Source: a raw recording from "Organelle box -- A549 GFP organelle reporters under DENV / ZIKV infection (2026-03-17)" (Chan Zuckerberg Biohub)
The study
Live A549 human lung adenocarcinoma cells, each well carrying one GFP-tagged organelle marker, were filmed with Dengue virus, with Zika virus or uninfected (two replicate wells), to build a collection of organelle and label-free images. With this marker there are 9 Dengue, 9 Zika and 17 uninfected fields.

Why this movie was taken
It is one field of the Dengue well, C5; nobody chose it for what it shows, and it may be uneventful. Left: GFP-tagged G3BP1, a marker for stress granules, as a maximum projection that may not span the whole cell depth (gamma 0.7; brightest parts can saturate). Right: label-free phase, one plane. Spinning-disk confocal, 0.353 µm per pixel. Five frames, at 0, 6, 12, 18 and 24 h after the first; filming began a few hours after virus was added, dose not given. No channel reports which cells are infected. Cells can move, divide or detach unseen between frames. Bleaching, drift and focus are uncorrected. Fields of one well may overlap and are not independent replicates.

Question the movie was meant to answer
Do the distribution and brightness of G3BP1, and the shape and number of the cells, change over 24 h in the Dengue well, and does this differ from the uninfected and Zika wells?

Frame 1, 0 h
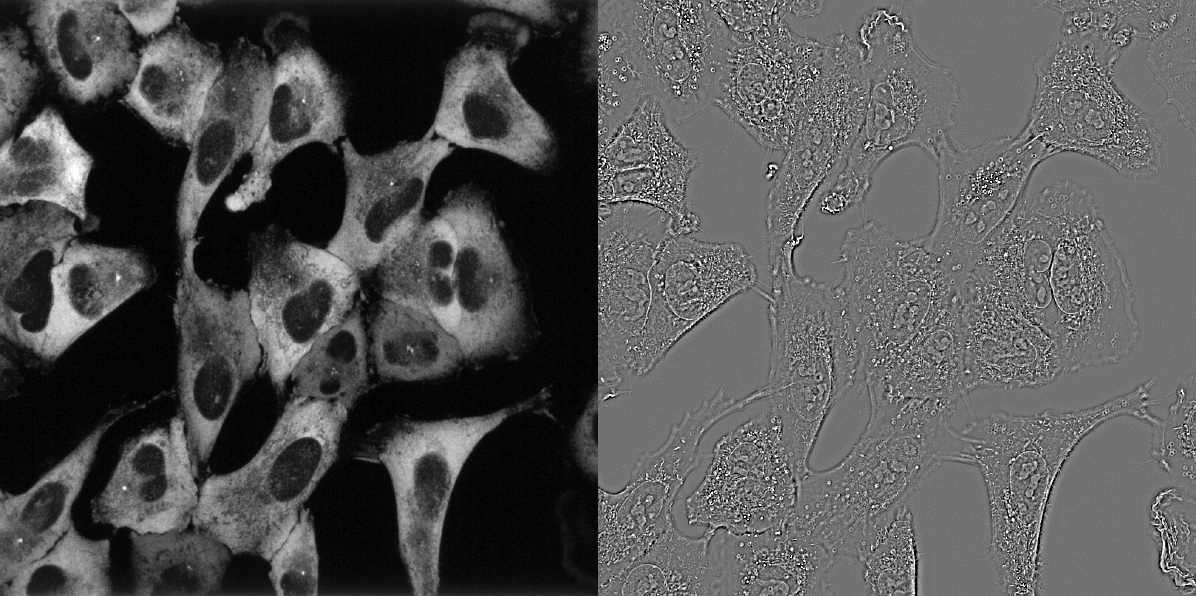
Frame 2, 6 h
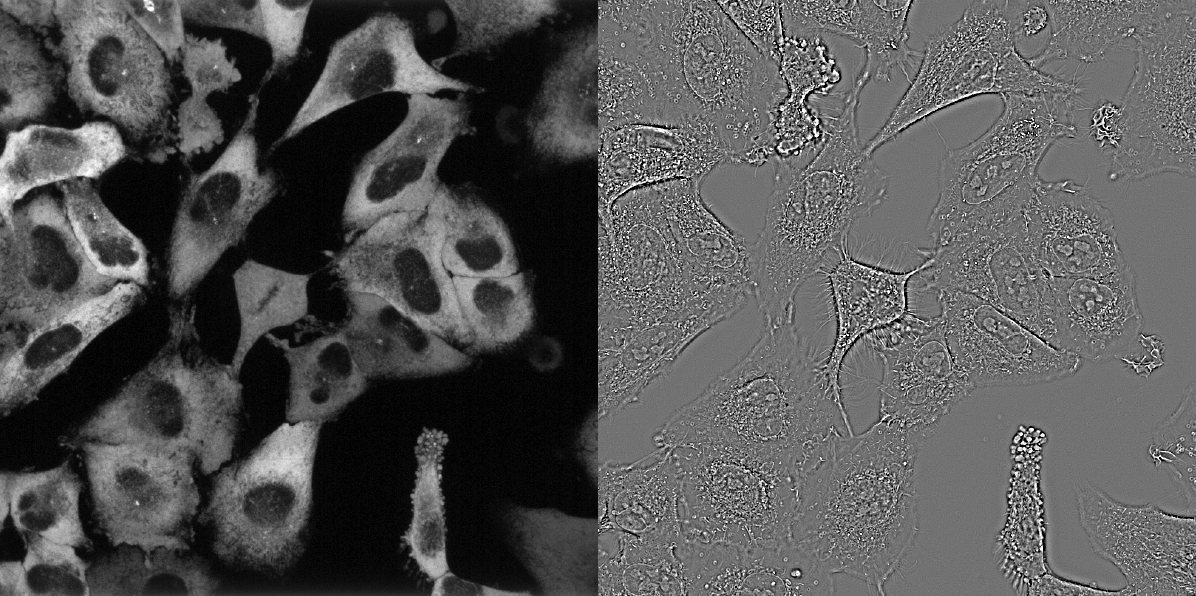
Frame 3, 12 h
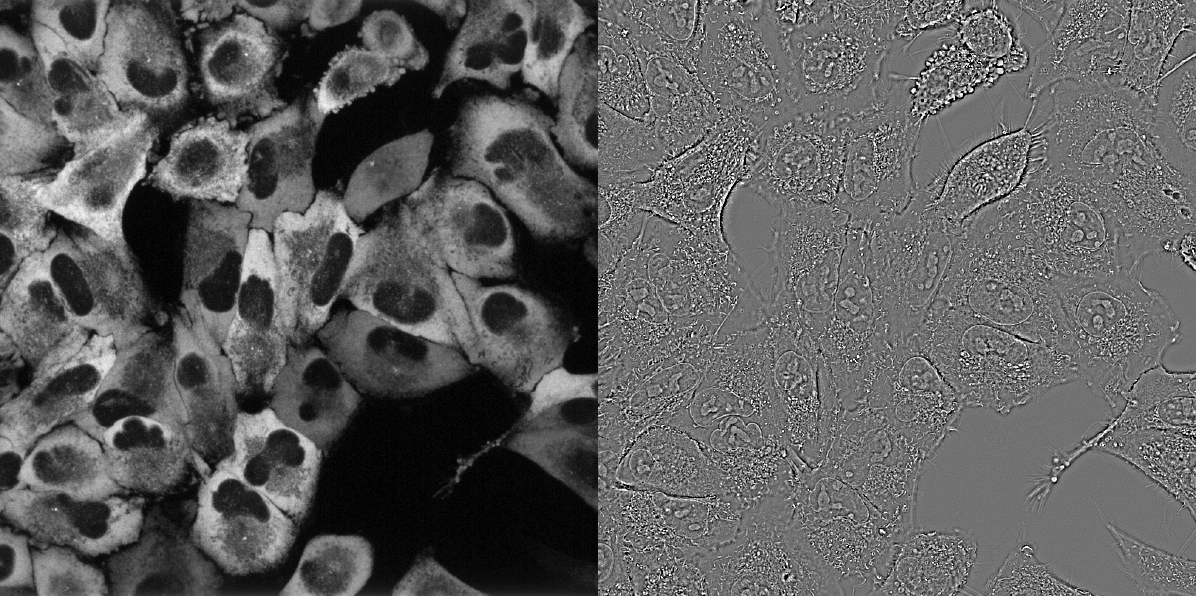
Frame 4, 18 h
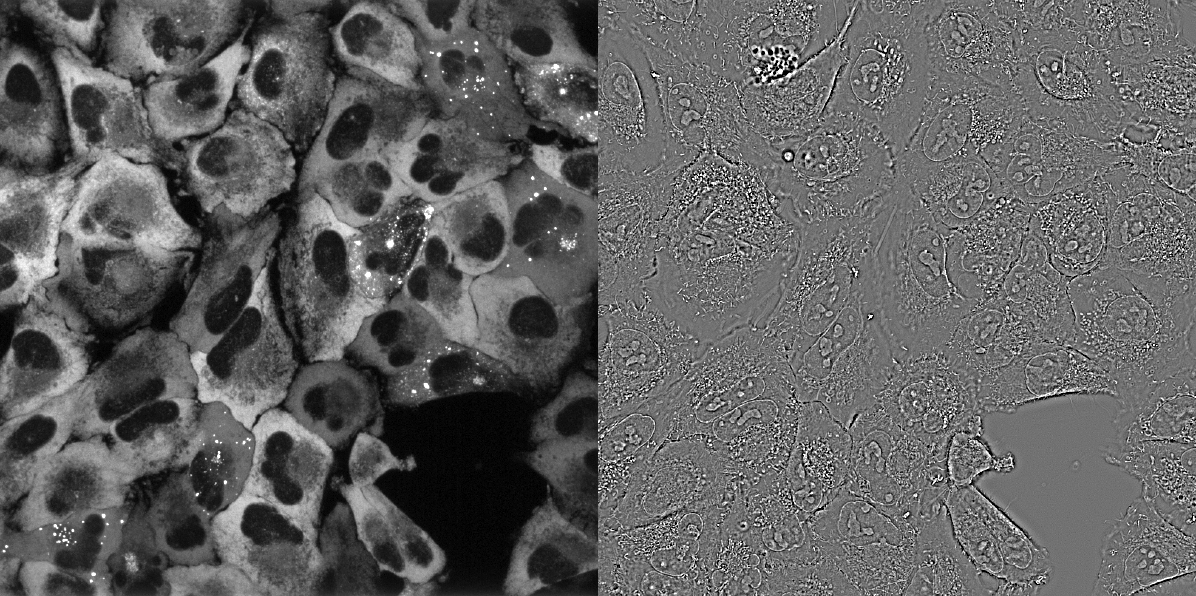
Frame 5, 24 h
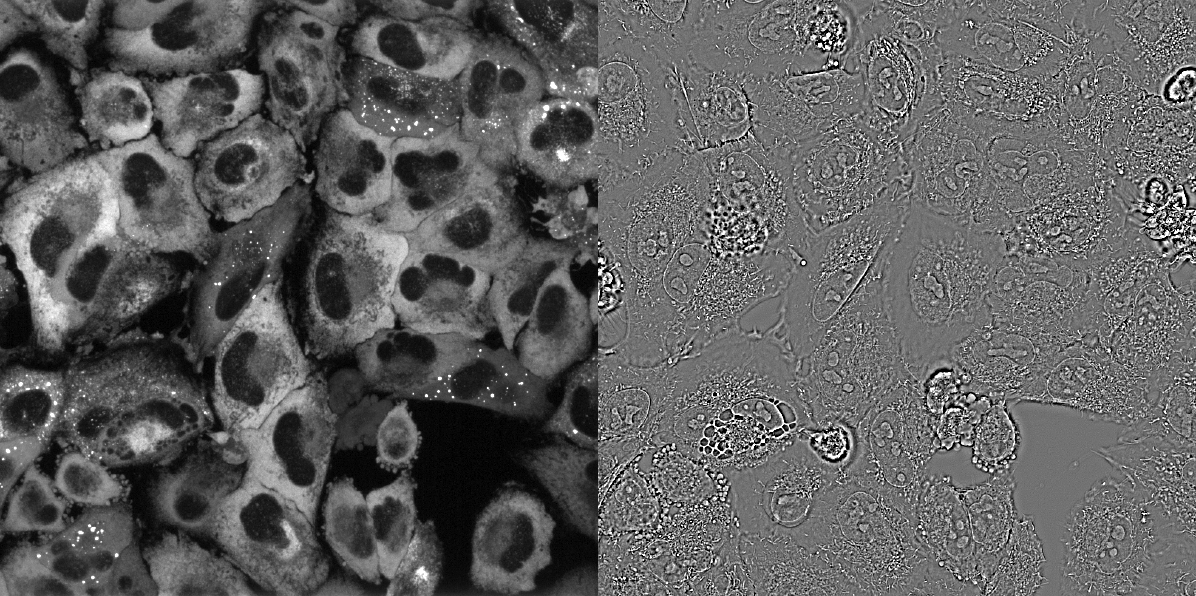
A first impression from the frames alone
G3BP1 condenses late and all-or-none in a minority of cells, and the responders turn over. Seen: about seven cells hold many bright cytoplasmic G3BP1 granules at 18 h and about ten at 24 h, while touching neighbours stay diffuse; none look like this at 0-12 h. The central elongated cell is diffuse at 18 h and granular at 24 h, and at least three 18 h responders cannot be found later. Known: G3BP1 condenses when translation stalls (PKR-eIF2α) or when RNase L cuts RNA, yet flaviviruses often suppress stress granules. Inference: the trigger lies inside single cells and fires asynchronously, for example viral dsRNA crossing a threshold, failure of viral suppression, or an interferon-primed antiviral response. Other stress in a crowded culture remains possible, because no channel marks infection.

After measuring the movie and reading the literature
Dengue and Zika wells: late G3BP1 granules
In all four infected fields examined (two Dengue, two Zika), but not in two uninfected ones, some cells gather the protein G3BP1 into many bright granules by 18 hours while touching neighbours do not, which fits an already described antiviral response although nothing here marks infection.

No channel shows infection, dsRNA, RNase L or PKR activity, so the cause is untested. What is seen is firm: many-granule cells rise late in 4 of 4 infected fields and in 0 of 2 uninfected fields, with one well per virus.

In the main Dengue field G3BP1 is smooth for 12 h apart from one or two perinuclear dots per cell, which uninfected cells share. At 18 h about seven cells, and at 24 h eight to ten, hold many granules while touching neighbours stay smooth. Strong peaks go 12, 14, 11, 95, 92. Automatic clusters go from 10 to 6 between 18 and 24 h, so I claim no further rise after 18 h. A second Dengue field ends at 79 peaks, two Zika fields at 106 and 327, two uninfected fields at 19 and 3. One uninfected cell was granular at 12 h, and one Dengue cell was speckled at 12 h in the second field.

Zika looks earlier by eye at 12 h, but the count in one of its two fields (32) is not far above an uninfected field (18), and only one Zika field has clearly more clusters. Crowding is a poor cause: controls crowd without a rise, and a sparse Zika field has one. Maximum projection stacks granules and can exaggerate number and brightness, but was applied equally to controls.

Turnover is partly supported. One cell was followed from smooth to granular. Of six responders followed, three stayed granular (one less surely) and three were lost; debris or a shrunken body lies near two of them. Loss of smooth cells was not measured, so granules are not shown to predict death.

The reader's asynchronous intracellular trigger fits and can be narrowed by published work. Wild-type A549 exposed to dsRNA form small G3BP1-positive RNase L-dependent bodies. The nearest paper opened, a review, reports these bodies with dengue, Zika and West Nile viruses, and RNase L is active in most but not all dengue-infected A549 cells. The granules here are compatible with that, but saturation and projection prevent separating them from stress granules, and their median apparent size, about 1.1 µm, equals that of the uninfected dots. Huh7 studies report few or no stress granules with dengue and foci in a minority to about half of Zika-infected cells.

So the finding is real in these fields, associated with the infected wells, and of a known kind. What is left as new is only same-cell timing, from a handful of cells. A viral reporter, frames every few minutes, and RNase L and PKR knockouts would decide cause and fate.

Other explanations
1. PKR-eIF2α stress granules or a mixture: for, G3BP1 granules, some large; flaviviruses do not inhibit G3BP1; against, A549 rarely makes SGs while RNase L works. About 0.35; needs p-eIF2α, TIA1 and knockouts, which cannot be tested here.
2. Well, crowding, medium or imaging stress: for, one well per virus; in main, granules rise as cells crowd. Against, both uninfected fields also fill (0.96 and 0.80 of area at 24 h) without a rise, and ZIKV_8 stays sparse (0.54-0.56) yet has 144 and 106 peaks. About 0.08; a well effect cannot be excluded.
3. Uninfected bystanders responding to interferon or dying neighbours: for, no infection marker, adjacent responders in ZIKV_3; against, responders beside non-responders in the Dengue field. About 0.07.
4. By-product of dying: for, 3 of 6 followed responders were lost; against, 3 of 6 stayed granular, as did a pair in ZIKV_8. About 0.05.
5. Saturation, projection, focus or display: against, fixed contrast and identical processing with no rise in controls. Below 0.02.

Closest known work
Nearest opened: PMC11234502 (review): RLBs in dengue, Zika and West Nile infection, enriching G3BP1, small and spherical; A549 commonly activates RNase L before PKR. Same cell line, marker and virus kinds; differs as a review, whose primary source (its ref. 71) I did not find or open.
PMC8177694 (opened, passages): DENV-2 in A549, RNase L active in most but not all infected cells; fixed smFISH, no G3BP1 time-lapse in passages read.
PMC7008361 (opened, passages): wild-type A549 form G3BP1-positive RLBs after poly(I:C), with live PABPC1 imaging; no flavivirus in passages read.
PMC5225315 (opened, passages): no SGs in DENV-infected Huh7, small foci in about 55% of ZIKV-infected Huh7; cites few sporadically oscillating SGs with DENV. Other cell line and marker.
PMC6613768 (opened, passages): about 10% of ZIKV-infected Huh7 with TIA-1 SGs (1-25% by marker), fixed time.
PMC11251458 (title and abstract opening only): RNase L and programmed cell death; a lead.
Left as new: only the same-cell onset and loss at 6 h spacing, in a handful of cells.

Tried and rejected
Low thresholds (0.08, 0.15) pick up texture and separate conditions poorly: at 0.08 main has 719 peaks at 0 h already. First hand ROIs often fell in nuclei or on granules and were discarded; in the second set some non-granular ROIs also did, so no group comparison is made.
Dimming of granular cells: not supported as a rule. Only one cell was followed, already dim at 18 h; in ZIKV_3 granular zones are brighter than the rest (0.299, 0.244, 0.208 against 0.194, 0.201, 0.187), in main 0.201 against 0.215 and then equal. Dim smooth cells exist in controls.
Smoothness: texture lower in granular zones in 8 of 9 measurable field-frames, but not main at 24 h (0.135 against 0.132); zones are not independent.
Earlier 'Zika in more cells': narrowed. ZIKV_3 has 22 and 29 clusters at 18 and 24 h, but ZIKV_8 (12, 11) resembles DENV_4 (7, 11) and main (10, 6), though in less cell area. At 12 h ZIKV_8 (32 peaks) is only modestly above U1_5 (18).
Peaks fall from 18 to 24 h in ZIKV_8 and slightly in main, against a steady rise.
Bright juxtanuclear G3BP1 patches in non-granular Dengue cells at 24 h, unseen in the two controls, were not quantified. Two unopened movie folders seen on disk were not used, since only five openings are allowed.

